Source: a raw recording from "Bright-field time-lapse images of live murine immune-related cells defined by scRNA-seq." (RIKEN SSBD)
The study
Single live mouse cells were filmed in bright field, then isolated by an automated cell picker and profiled by single-cell RNA sequencing, which gave each cell its type. One set covers three cell lines (T cell, leukemia, hematopoietic progenitor), the other primary blood CD4+ T, CD8+ T and B cells.

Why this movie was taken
It is one recording of many in a collection that pairs each cell's images with its sequencing-defined type; it was not chosen for any event. It shows one cell assigned to the T cell line, apparently imaged in a mixture of the three lines (inferred from the file name). No treatment, stimulus or control is recorded; medium, temperature and substrate are unknown. Single greyscale panel, transmitted light, one focal plane, 20x objective, no fluorescent marker: brightness is optical contrast and depends on focus. 30 frames, 1 min apart, 0 to 29 min. Field 32 x 32 µm, enlarged 4x to 400 x 400 pixels (0.08 µm per pixel as shown), fixed contrast, no frames dropped or averaged. The crop appears re-centred on the cell in each frame (inferred), so travel across the dish cannot be read.

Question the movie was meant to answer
What do the outline, size and internal texture of a live cell of this type look like in bright field, and do they change over 29 min?

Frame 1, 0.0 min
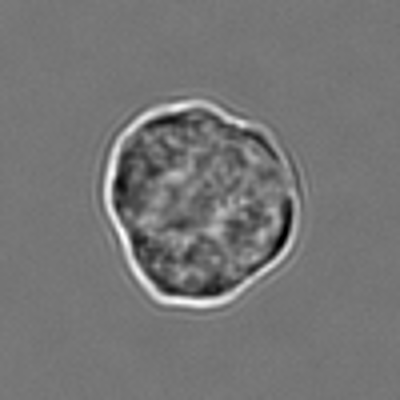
This is a single mouse T-line cell, a cycling lymphoid cell whose plasma membrane is backed by a thin actomyosin cortex. In lymphocytes generally, cortical tension rounds the cell up, while local actin assembly or a weakened membrane-cortex attachment pushes out ruffles or blebs. The nucleus normally fills most of the volume, squeezing mitochondria, vesicles and the centrosome into a narrow rim of cytoplasm. With no stimulus recorded, the movie probes how much a living cell's outline and interior fluctuate on their own over half an hour, before sequencing identifies it.

At the start the cell is compact and probably alive, with an unbroken, sharply refracting border and a richly textured interior. It spans about 15-16 µm, much larger than the 6-8 µm typical of resting mouse T cells and in keeping with a growing, proliferating line. The cortex is not evenly rounded: the outline has blunt corners, flatter stretches and shallow indentations, suggesting uneven tension or gentle protrusion, though one frame cannot say whether these shapes are moving. No uropod or leading lamella marks a migrating cell. The granular texture probably mixes organelles with chromatin, as no nuclear envelope can be traced confidently, and there is no cleavage furrow or obvious chromosome plate.

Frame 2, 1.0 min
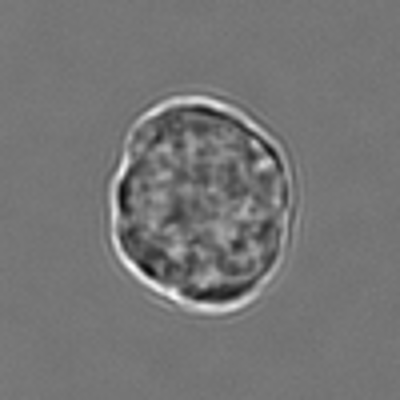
The cortex is being remodelled within a minute, so the uneven outline seen at the start is dynamic rather than fixed. One shallow indentation has filled out into a smooth curve, a flattened flank now bows outward, and a new notch has formed where the border was convex. These local shifts are around a micrometre, while the cell becomes slightly narrower and longer with little obvious change in projected area. That favours redistribution of cell contents over swelling or shrinkage.

Probably, actomyosin tension rises at the notch while cytoplasm pushes out where the cortex is weaker or actin is assembling; shallow blebbing and ruffling cannot be told apart here. A loosely attached cell could also roll, presenting another profile. The granular interior has rearranged too much to match grains between frames, which fits organelle movement, rolling or a small focus change. The border remains continuous, and no stable front or uropod has appeared.

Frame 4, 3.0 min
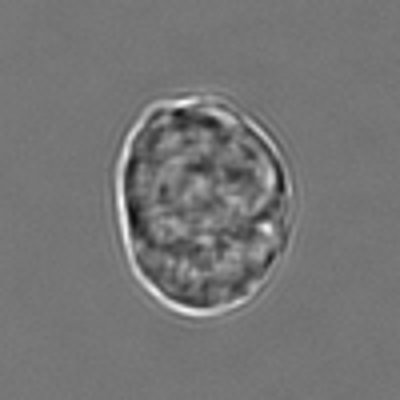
The cortex keeps remodelling without settling on a front. The lobe beside the earlier notch bulged further during the first minute, then by 3 min both lobe and notch were gone, leaving a smooth, gently curved flank. A shallow indentation appeared briefly on the opposite flank, and one end of the cell is now flattened. Inflation and loss within a minute or two fit blebs being retracted by actomyosin, or short-lived ruffles, although rolling could also replace one profile with another. The cell's length and width have barely changed, so there is still no sign of net swelling or shrinkage.

The flank that dipped at 2 min has meanwhile lost its strong refracting border along much of its length. Only a thin outer edge remains there, with a bright inner line and a small, strongly refracting body inside it. This could be a low bleb, with membrane lifting off the old cortex, or a fold of membrane; a second edge inside the flattened end looks like a similar overlap. Curved lines also suggest a rounded compartment about 9 µm across, possibly the nucleus, but the line nearest this flank is shared with the altered border, so the compartment is doubtful.

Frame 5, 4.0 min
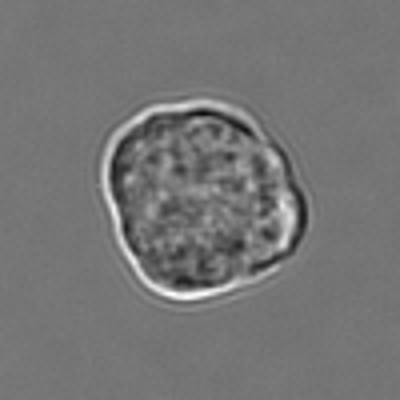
The cell has rounded up from an elongated form and pushed a blunt lobe out of one flank, the largest shape change in these notes so far. Its long axis shortened from about 17.5 to 16 µm while its width grew from about 14 to 16.5 µm, and the projected area is roughly unchanged. That again favours redistribution over swelling.

The lobe, some 4-5 µm across its base, sits between a notch and a nearly straight stretch of border, on the flank that held the refracting body. Probably, cortical contraction elsewhere drives cytoplasm into a locally weaker cortex, as in a bleb, though actin-driven protrusion or rolling remains possible. The lobe's edge has the opposite contrast to most of the border, so it probably lies at a different height.

The fold at the flattened end, the curved internal lines and the refracting body are no longer visible. The interior is now finely granular, so the proposed nuclear outline is not supported, although a focus shift or rolling could hide it.

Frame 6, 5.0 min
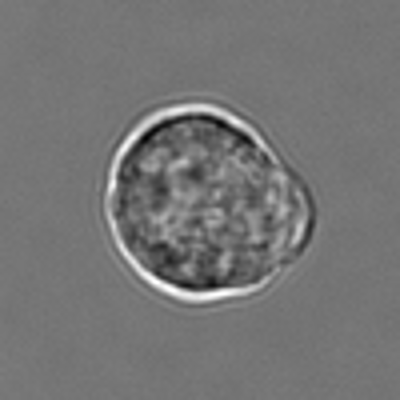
The cell has rounded its main body while keeping the lobe, so contractile cortex and protrusion now look like separate domains. The corners and flattened flanks of 4 min have smoothed into a nearly circular arc. On the same flank as before, the notch has gone and the lobe has become a smooth cap about 7 µm across its base, standing roughly 2 µm beyond the body. Overall dimensions remain about 16-17 µm by 15.5 µm, again without clear swelling.

Curved lines inside the cap roughly continue the outline of the body, and the space beyond them looks less granular. This fits a bleb, in which membrane lifts off the cortex and fluid cytoplasm enters ahead of organelles; the lines could be the old cortex. A thin actin-driven sheet or overlapping fold would look similar. In other cells a bleb expands for about 10-30 s and is drawn back over 1-2 min (PMC4632591). A lobe seen in two frames a minute apart could therefore be one bleb or two in succession, and neither makes it a migratory front.

The coarser interior texture may reflect organelle movement, rolling or focus; no nuclear outline is clear.

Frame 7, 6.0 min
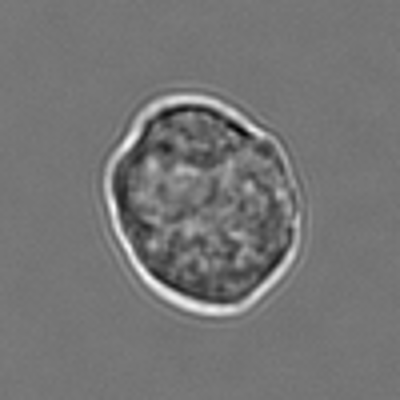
The cell has taken back its lobe within a minute and become elongated again, so the division into rounded body and protruding cap was temporary. Where the cap stood about 2 µm proud, the flank is now a shallow arc. The lobe, seen only at 4 and 5 min, lasted less than 3 min, which fits a bleb whose membrane regains an actomyosin cortex and is pulled in; a folding ruffle or rolling could look similar. The border there is still thin and uneven, perhaps because membrane is still folded or lies at another height.

The cortex has meanwhile indented on the opposite flank, and with a fainter dent across from it this sets off a broad, blunt end. The cell now measures about 18 by 15 µm with similar projected area, so contents were probably displaced along its length without net swelling. The blunt end is full of granules and keeps a strongly refracting border, so it is a body deformation rather than a fresh bleb, and the protrusive site has not clearly moved from the altered flank.

A smoother patch some 4 µm across appears inside, but its identity is unclear.

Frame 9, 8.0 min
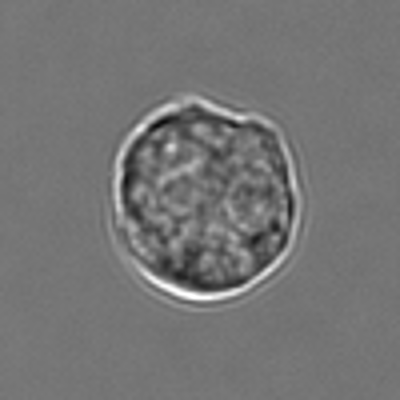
The cell draws in the broad end it formed at 6 min and rounds up, which looks like another turn of its protrude-and-retract cycle. By 7 min the notch behind that end has nearly filled out and the end has narrowed to a blunt bump about 3-4 µm across. By 8 min only a small corner remains, with a new shallow dent beside it. The length falls from about 18 to 17 and then 16.5 µm, while the width stays near 15 µm. The slightly smaller projection could mean a taller cell, tilt or slight shrinkage; volume cannot be read from one focal plane.

Probably, actomyosin is pulling the end in while the cortex softens or refolds elsewhere, though rolling remains possible. One lower flank now has a faint, doubled border, perhaps a low bleb or folded membrane.

A short refracting line stays in roughly the same place inside through all three frames, hinting at a lasting structure such as a nuclear fold, but its identity is unproven.

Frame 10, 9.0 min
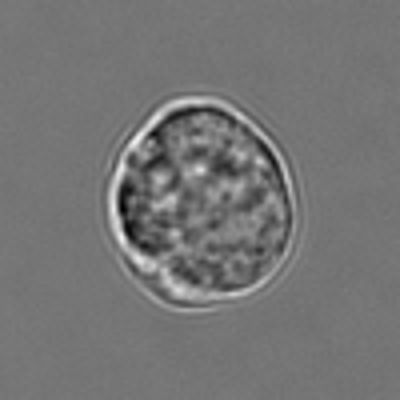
The cell has pushed out a low, smooth cap close to the flank where the border looked doubled at 8 min, making a bleb there more likely. The cap is about 8-9 µm across its base and stands 1-1.5 µm beyond a bright inner line that roughly continues the outline of the body. The narrow space between them lacks the body's granules, as expected if membrane has peeled off the cortex and only fluid cytoplasm has entered. The inner line, probably the old cortex, has a small gap, but a folded ruffle overlapping the body could look the same.

At the opposite end, the corner and dent have relaxed into a smooth, narrower dome, leaving the cell egg-shaped. Contraction there may have helped drive the cap, though rolling could produce both changes. The cell is about 17 by 15 µm, with the cap adding the length.

The short refracting line has gone, weakening my suggestion that it was a lasting nuclear fold.

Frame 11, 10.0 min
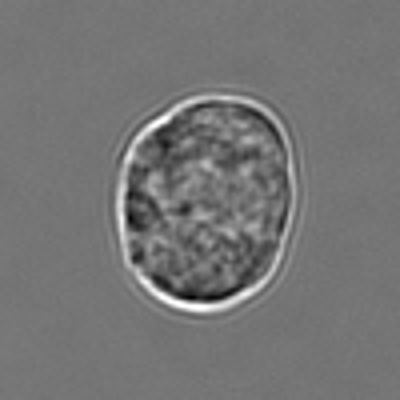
The cell seems to absorb its cap into the body instead of pulling it back, a different ending from the lobe lost by 6 min. The capped end still reaches about as far out, but the inner line has gone, granular contents now extend almost to the edge, and the border there is single and strongly refracting. Probably a new actomyosin cortex has assembled under the bleb membrane while the old one came apart, letting organelles move in. A small notch on one flank may mark the cap's former base. Rolling or a focus change could also hide the inner line, so this remains an inference.

The opposite dome has broadened, with a shallow dent at its shoulder, and the flanks are straighter. The egg-shaped cell is now an oval of about 17.5 by 14 µm, without clear swelling.

A curved line encloses a patch about 2.5 µm across beside one flank, perhaps a vesicle or membrane fold. No nuclear outline is clear.

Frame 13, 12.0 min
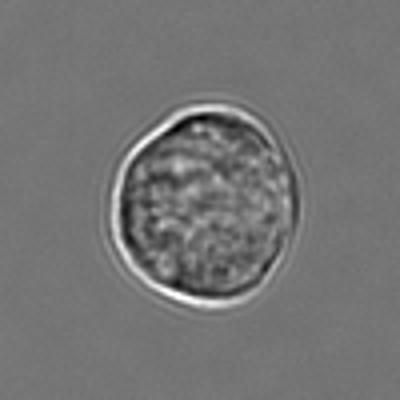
The cell goes through another cycle of contraction and protrusion, dimpling at several places and then rounding up as one flank bulges. At 11 min the cortex forms a blunt corner at one end and indents both flanks, giving the body a faint waist. By 12 min the waist is gone, so it was not a lasting cleavage furrow, and the corner has relaxed into a dome beside a nearly straight shoulder. The cell shortens from about 17.5 to 16 µm and widens from 14 to 15 µm, with similar projected area, so contents were again displaced without clear swelling.

The flank that bulged at 11 min now carries a low cap about 8 µm long, with a thin, reversed-contrast edge outside a granular inner boundary. This is probably a bleb, though a fold or rolling could match. The previously capped end keeps its single border and granular contents, mildly supporting absorption.

The curved patch has vanished, and a dense spot near one flank appears only at 11 min, so neither shows a lasting organelle.

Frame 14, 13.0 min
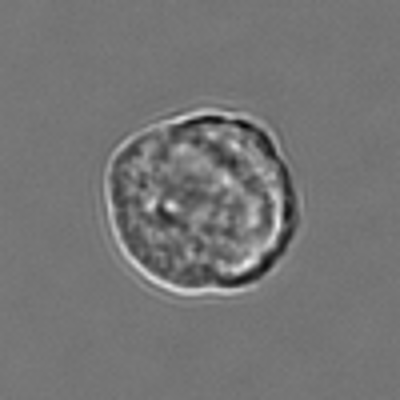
The cell now carries a crescent about 11-12 µm along its base on the flank that had the low cap, while the rest of the body becomes more compact. A continuous inner line sits 1-1.5 µm inside the membrane, and the space between them is smooth and free of granules. The crescent meets the body at a small notch at each end. This strengthens the bleb reading: probably membrane is peeling sideways off the cortex, and fluid cytoplasm fills the gap ahead of organelles. Blebs elsewhere expand within 10-30 s (PMC4632591), so the crescent may be the cap grown wider or a new bleb at the same place. A folded ruffle remains possible, and the border elsewhere has thinned, so a focus change or tilt may exaggerate the contrast.

The cell shortens from about 16 to 15 µm while its width barely changes. Its projected area differs from a minute ago by only 2-4%, too little to show any change in volume because the crescent's edge is hard to place. Contraction away from the crescent may supply the pressure for it.

A strongly refracting pair of spots, about 1.5 µm apart, appears inside beside a smoother patch. They could be vesicles or a nuclear fold, but one frame cannot decide.

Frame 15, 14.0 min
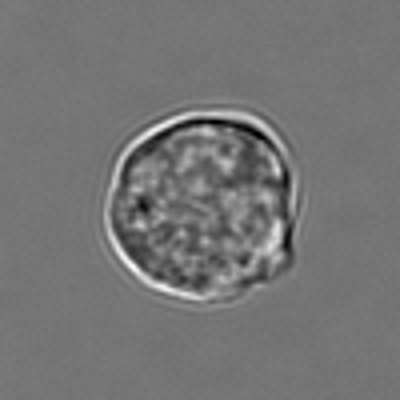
The cell breaks up its crescent-shaped bleb within a minute, leaving one puckered corner about 3-4 µm wide. The smooth gap has narrowed along the flank, and the continuous inner line survives only as short pieces. Granular contents now come close to the membrane beside the corner, where the border is thin and irregular. Because the outer edge has moved in little, this looks like a mix of the two endings seen before: the old cortex probably comes apart and lets cytoplasm fill in, while new actomyosin gathers the slack membrane into folds. Crumpling favours a collapsing bleb, though a ruffle folding back or a tilt of the cell could look similar.

Elsewhere the cortex has smoothed its bumps and notches into an almost circular arc, as expected if tension has evened out. The cell remains about 15 µm across, without clear swelling or shrinkage. The bright pair of spots is gone and a single dense spot lies closer to the membrane; whether they are the same structure is unknown.

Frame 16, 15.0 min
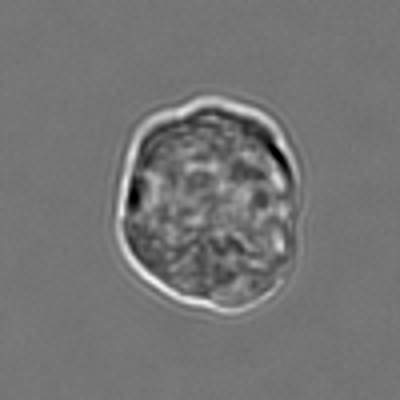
The cell pushes out again where its last bleb collapsed. The puckered corner of 14 min has given way to a smooth, low lobe about 6 µm across its base, set off from the body by a kink on one side. Its outer zone looks smoother than the interior, and broken, wavy lines lie inward of it, possibly remnants of old cortex or folded membrane. Probably the cortex there was still thin, so pressure reinflated the slack membrane; an unfolding ruffle or rolling could look similar.

The near-circular rest of the body has also changed: the opposite end carries a blunt bump beside a shallow dent, and one flank has flattened. The cell lengthens from about 15.5 to 17 µm and narrows from 15 to 14.3 µm, so the even tension I inferred was brief and contents were redistributed without clear swelling.

A dense body now lies against the flattened flank, perhaps the 14 min spot moved outward, although refraction at the border could produce it.

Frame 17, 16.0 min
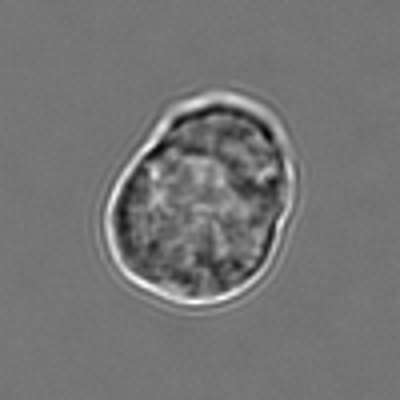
The cell has smoothed its reinflated lobe back into the body and now constricts elsewhere, so the bulging site has shifted again. Where the low lobe and broken inner lines lay at 15 min, the flank is an even arc with a single border and granules close to it. Probably a new cortex formed there and the old remnants dispersed, although refocusing or rolling could hide them.

The cortex now dips on both flanks, shallowly on one and as a sharper notch on the other, setting off a broad end about 11-12 µm across. A curved dark line inside partly separates this end from the larger body. It could be old cortex, a fold or a nuclear edge; the granules beyond it argue against a fresh, fluid-filled bleb. The unequal indentations resemble the transient waist at 11 min, so they are not evidence of cytokinesis.

The flattened flank bows outward and its dense body has gone, favouring border refraction over an organelle. At about 17 by 15 µm, the cell shows no clear swelling.

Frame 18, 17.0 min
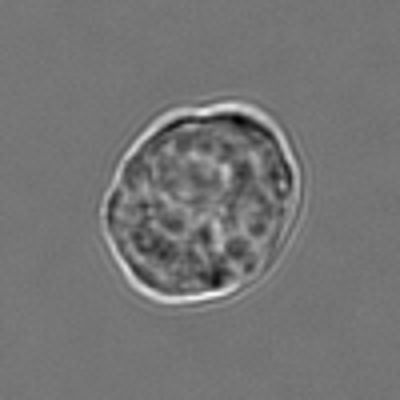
The cell collapses its broad end and pushes out a new cap on the flank that carried the sharp notch, so a constricted site becomes a protruding one within a minute. The cap runs about 9 µm along the flank, with a thin, reversed-contrast edge outside a smooth gap of about 1 µm and the granular body. It resembles the earlier bleb caps: contraction elsewhere probably drives fluid under membrane peeling from the cortex, though a fold or rolling could match.

The opposite notch has smoothed and the far end has shortened and dimpled, so the waist was again temporary. The cell goes from about 17 by 15 to roughly 16.5 by 15 µm, without clear swelling.

The curved internal line has gone, weakening the nuclear-edge reading. Several rounded bodies, 1-2 µm across, now stand out beside the cap, possibly vesicles or other organelles brought into focus; one frame cannot show that they are newly formed.

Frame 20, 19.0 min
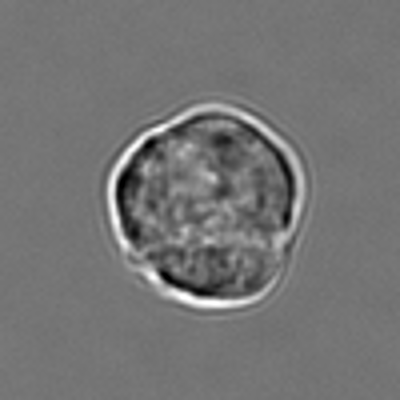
The cell collapses its cap and then pinches off the outline of a broad end, moving from bleb retraction to paired indentations within two minutes. At 18 min the smooth cap has become a nearly straight, ragged flank with short strips of membrane beside the granules, as expected if returning actomyosin crumples slack membrane.

By 19 min the cortex indents on both sides, with a pucker on one flank and a sharper notch on the other. They set off an end about 11-12 µm wide and 5 µm deep, and a band of altered texture runs between them. The narrowing is slight: the outline is only about half a micrometre narrower at the indentations than beyond them. The end is full of granules, so it is not a fresh, fluid-only bleb. Probably local cortical contraction has folded the surface on each side, with the texture band marking folded membrane above or below the focal plane, though rolling could present a similar profile. So shallow and unequal a pinch gives no support for a contractile ring, and the paired dips at 11 and 16 min were temporary.

At about 16.5 by 15.5 µm the cell shows no clear swelling. The rounded bodies seen at 17 min can no longer be identified, so lasting vesicles remain unproven.

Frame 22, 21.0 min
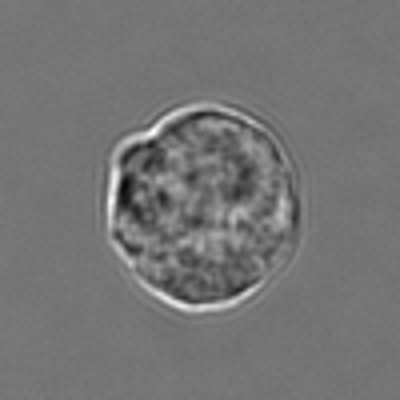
The cell releases its paired indentations within a minute and then indents elsewhere, so the pinch was again temporary and not a lasting cytokinetic furrow. By 20 min the pucker and sharp notch have filled out, the texture band has gone and the outline is almost circular, about 16 µm across, as expected if local contraction relaxed. A focus shift may contribute, because the whole border also thinned.

By 21 min the cortex has folded into a new sharp notch, close to the shallow dent of 19 min. It sets off a blunt, granule-filled shoulder, so organelles already occupy this bulge. Across the cell, the flank that carried the sharper notch now has a low cap about 8-9 µm long, with a thin, reversed-contrast edge outside a broken inner line. This is the side that carried the lobe at 4-5 min, the crescent at 13 min and the cap at 17 min. The return of protrusion there fits a cortex that stays weak or loosely attached on one side better than a new weakness left by the notch two minutes earlier, though rolling or tilt could match.

The cell measures about 16.5 by 15.5 µm, without clear swelling. No lamella or uropod has appeared, but protrusion is not spread evenly around the cell.

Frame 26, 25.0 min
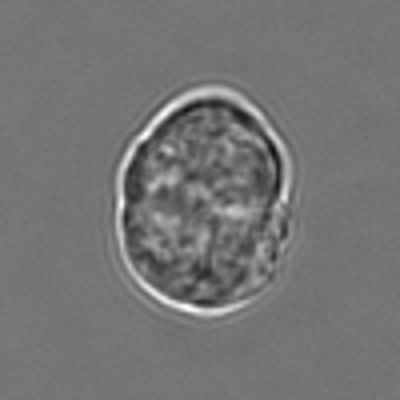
The cell has kept remodelling one restless flank while elongating, so blebbing and shape change seem linked, although no lamella or uropod forms; whether the cell is travelling cannot be read. The granule-filled shoulder and its sharp notch smoothed away by 22 min, while the capped flank became a blunt corner edged by beaded, broken lines, then indented by 23 min. At 24 min it refilled as a smooth lobe about 4-5 µm across beside a nearly straight stretch, and by 25 min the lobe had crumpled into a ragged, folded patch about 5-6 µm long. This fits a bleb reinflating over weak cortex before returning actomyosin gathers its slack membrane, though ruffling or rolling could match.

The neighbouring end, bounded by shallow dents at 24 min, has meanwhile grown into a dome with granules close to its single border. The cell goes from about 16.5 by 15.5 to 18.5 by 14 µm with similar projected area, so contents were probably pushed lengthwise without clear swelling. The shallow side dents do not form a cleavage furrow, and no nuclear outline is clear.

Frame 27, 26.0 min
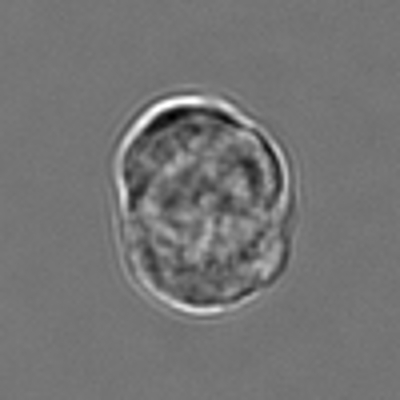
The cell re-inflates its restless flank while drawing in the dome at its end, repeating the collapse-and-refill cycle seen there from 22 to 25 min. The ragged patch has become a smooth lobe about 4-5 µm across its base, with a thin, reversed-contrast edge and a kink at each side. Probably cytoplasm has refilled slack membrane before a firm cortex could form, though an unfolding ruffle or rolling could match.

On the opposite flank, a stretch that included one of the shallow dents now has a faint, doubled border, perhaps a low bleb. The dent and the kink across from it give the cell a slight waist, little more than half a micrometre deep.

The dome has flattened and gained a dent at one shoulder, with a dark, nearly granule-free crescent up to 1 µm thick beneath its border. This could be fluid under lifting membrane, but refraction at a steeper edge is as likely. A curved line also sweeps across the body below the dome, perhaps a fold or part of a nuclear edge. The length falls from about 18.5 to 17.5 µm, but the projected area is unchanged because the lobe adds width, so contents have been redistributed rather than lost.

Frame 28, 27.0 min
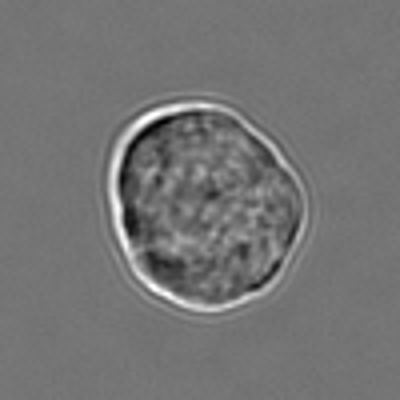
The cell shortens and widens, absorbing its small lobe into a broader, granule-filled bulge. It is now a slightly oblique oval of about 17 by 15.5 µm. Its projection is only 1-3% larger than a minute before, within the scatter between frames, so contents have again moved without evidence of swelling.

On the restless flank, the lobe and its kinks have given way to a blunt dome about 8 µm across its base, beside a nearly straight stretch of border. The dome's edge is still thin at its tip, but the inner line has gone and granules lie close beneath the membrane, so it is not a fresh, fluid-only bleb. Probably new cortex is forming under the membrane while contraction at the ends pushed cytoplasm sideways, though rolling could match.

The opposite flank has bowed outward with a single border, so the low bleb I suggested there at 26 min did not grow into a cap and may have been only a fold. The dark crescent at the end has thinned and now follows the neighbouring border, favouring edge refraction over fluid under lifting membrane.

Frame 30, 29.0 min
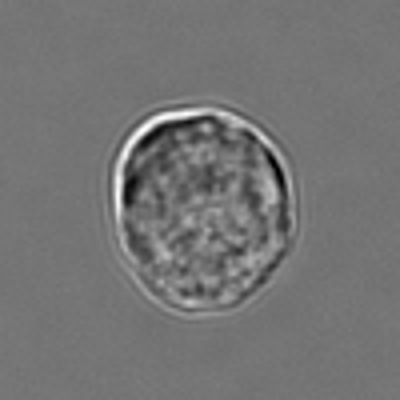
The cell draws in its granule-filled dome and ends the recording as a compact oval, with its weakest borders still around the same side. By 28 min a sharp notch pinches one edge of the dome. On one side of the notch the straight stretch has bowed out with a thin edge; on the other a low crescent, about 9-11 µm long with a reversed-contrast edge and a bright inner band, runs along the lower flank. Weak border now covers about half the outline, the most in the recording. By 29 min the notch is gone, the dome is reduced to a small corner and the straight stretch has regained a refracting border, but the lower flank stays thin-edged. Probably, contraction around the dome pushed cytoplasm under a weaker cortex that has so far re-formed only in part, though tilt, rolling or refocusing could match.

Width falls to about 14 µm at a length near 16.5 µm. The projection is a few per cent smaller than at 27 min, but the uncertain edge of the thin border makes that no evidence of shrinkage.

Over 29 min, outline and texture changed nearly every minute without net swelling or completed division. Protrusion was reversible yet biased to one side, which fits a living, contractile cortex that is weaker there; its cause and the nuclear outline remain unresolved.

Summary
This T-line cell behaves as a pressurised body held by a contractile shell. Probably, actomyosin tension rounds it and drives fluid under membrane where the cortex is weak, making blebs that a rebuilt cortex then pulls in or fills; no marker confirms these molecules. The uneven outline at 0 min changed within a minute. A lobe rose at 4-5 min and was gone by 6 min. A cap at 9 min filled with granules by 10 min. The clearest bleb, a smooth crescent outside a continuous inner line at 13 min, crumpled at 14 min and bulged again at 15 min. Shallow paired indentations at 11, 16 and 19 min were each gone by the next frame. From 21 to 27 min one flank repeatedly bulged, crumpled and refilled, while the cell elongated to about 18.5 µm at 25 min. At 28 min about half the outline was thin-edged. It ended as a compact oval, without completed division. Protrusion kept returning to one side, but travel cannot be read, so whether that side acts as a front is unknown.

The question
The movie answers this partly. The outline is clear: a rounded cell with corners, notches and passing caps, which changes almost every minute (compare 0, 6, 13, 19 and 29 min). The border shifts by a median of about 0.45 µm per minute, against 0.25-0.3 µm in three other T-line cells. Size is fairly clear in projection: about 15-18.5 by 13-16.5 µm, depending on where the refracting edge is drawn. Area scatters by about 3% and drifts by about 1%, though one focal plane cannot give volume. Two of the three other T-line cells have similar area and the third is smaller, so size and restlessness vary within the line. Internal texture is least certain. It stays granular, but little of its pattern can be matched from one minute to the next, whereas a round leukemia cell filmed in the same way keeps its pattern. Stirring of the contents, out-of-plane rolling and focus shifts remain possible, and no nucleus or organelle could be followed reliably.

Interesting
1. Thin or reversed borders faced the same side in most frames, and mean border contrast there was less than half that of the far side. Other cells did not share this bias, so uneven illumination is unlikely, and free rolling should have spread the sites. A persistently weak or loosely attached cortex would explain it; a lasting tilt is the main rival. Confidence is fair in the pattern, low in the cause. Compare this side with travel in the uncropped field, and image ezrin, which links membrane to cortex.

2. The paired indentations narrowed the cell only slightly, by about half a micrometre or less, so passing cortical contraction or folds are likelier than abortive cytokinesis. Indented stretches did not bulge next more often than chance at one-minute sampling, despite the cap over a notch at 17 min. Chemotaxing *Dictyostelium* does bleb preferentially from concave regions (PMC5532237), so faster imaging of myosin, F-actin and membrane is needed.

3. Bleb endings differed: some caps crumpled, as at 14, 18 and 25 min, while others filled with granules, as at 10 min. In other cells, blebs expand in 10-30 s and retract in 1-2 min (PMC4632591), so frames a minute apart can miss or merge events. Film every few seconds in 3D, with myosin inhibited as a test.

